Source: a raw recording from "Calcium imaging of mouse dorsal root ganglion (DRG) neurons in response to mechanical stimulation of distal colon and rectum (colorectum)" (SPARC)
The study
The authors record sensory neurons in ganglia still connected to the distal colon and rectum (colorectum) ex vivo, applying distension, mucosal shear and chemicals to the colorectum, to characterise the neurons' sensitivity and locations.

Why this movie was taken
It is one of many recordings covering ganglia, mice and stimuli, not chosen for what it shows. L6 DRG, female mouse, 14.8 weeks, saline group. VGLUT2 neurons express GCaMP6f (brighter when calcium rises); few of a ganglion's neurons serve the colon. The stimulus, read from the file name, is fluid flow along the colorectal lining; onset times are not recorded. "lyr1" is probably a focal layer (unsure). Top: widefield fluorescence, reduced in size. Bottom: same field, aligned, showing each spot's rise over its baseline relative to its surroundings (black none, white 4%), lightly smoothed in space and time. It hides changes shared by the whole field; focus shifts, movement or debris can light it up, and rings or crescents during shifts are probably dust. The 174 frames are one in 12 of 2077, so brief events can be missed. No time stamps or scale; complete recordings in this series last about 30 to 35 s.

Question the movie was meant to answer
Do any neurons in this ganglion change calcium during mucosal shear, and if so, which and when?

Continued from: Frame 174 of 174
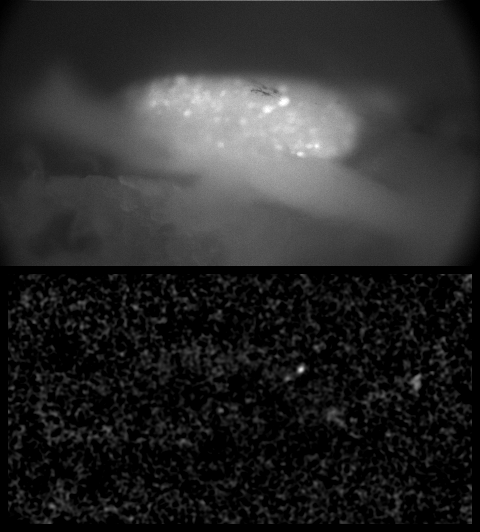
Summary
Colorectal afferents have their cell bodies in this ganglion. Force on the lining should trigger spikes that can invade the soma, admit calcium and brighten GCaMP6f, with clearance afterwards. Times assume a 30–35 s recording.

One neuron beside the brightest pair starts raised and fades by about 5 s. Between about 4 and 7 s, four others rise in turn: one just beyond the pair, one at the upper margin away from it, one at the far end and a second upper-margin one. The first two hold about 4% for 8 s or more. The upper-margin soma pauses near 15 s and resumes, the far-end soma and the second margin soma each rise twice, and all four are quiet by about 25 s. A central soma pulses from about 5 to 14 s and peaks near 17 and 22 s, always as the tissue beside it darkens. Two neurons beside the pair fire on to the end. Most somata never visibly change.

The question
Yes, some neurons change calcium, and four are probable shear responders: the neuron just beyond the pair (about frames 19–107, again 110–124), the upper-margin soma (25–75 and 84–112), the far-end soma (28–60 and 73–133) and the second upper-margin soma (35–50 and 70–85). Their 4–5% rises, each at one fixed soma, exceed what the measured motion could produce (under 1%), and most neighbouring somata stay flat. All four places also brighten in both distension recordings of this ganglion, and three of them, all but the far-end one, in its other shear recording. Afferents driven by both stimuli are a known class, about 18% of L6 colorectal afferents [PMC6513768]. Flow onset is not recorded, so the link to shear is probable, not proven. The two neurons beside the pair (frames 1–25, 57–65, 119–147 and 150–174) are raised before or after this period and look spontaneous; they are different cells from the one just beyond. The central soma moves opposite to its neighbouring tissue and stays flat in the other shear recording, so its signal is probably mechanical or optical. Small or brief responses could have been missed.

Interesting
1. The responders have different patterns: two long plateaus, and two that rise twice. Endings in different layers of the gut wall, or adaptation, might explain this. I am fairly confident in the patterns, not the cause. Full-rate traces with logged flow, repeated several times, would test it.

2. The ganglion lies displaced by about a tenth of a soma width from about 5 to 25 s, much the same period in which the four neurons are active, and then returns. Flow or gut movement may pull on it through its nerve, which would make the displacement a rough marker of the stimulus. The first neuron rises about a second before the strong local disturbance, so motion is not what lit it. Logging flow and blocking nerve conduction would separate the two.

3. One neuron beside the pair is active at the start, at the end and, at changing times, in the ganglion's three other recordings. It may fire spontaneously. My confidence is moderate; a no-flow recording would test it. The very bright lower-margin somata show no sustained rise. They may not serve the colon, or high resting calcium may limit further brightening; high potassium and colonic retrograde tracing would distinguish these.

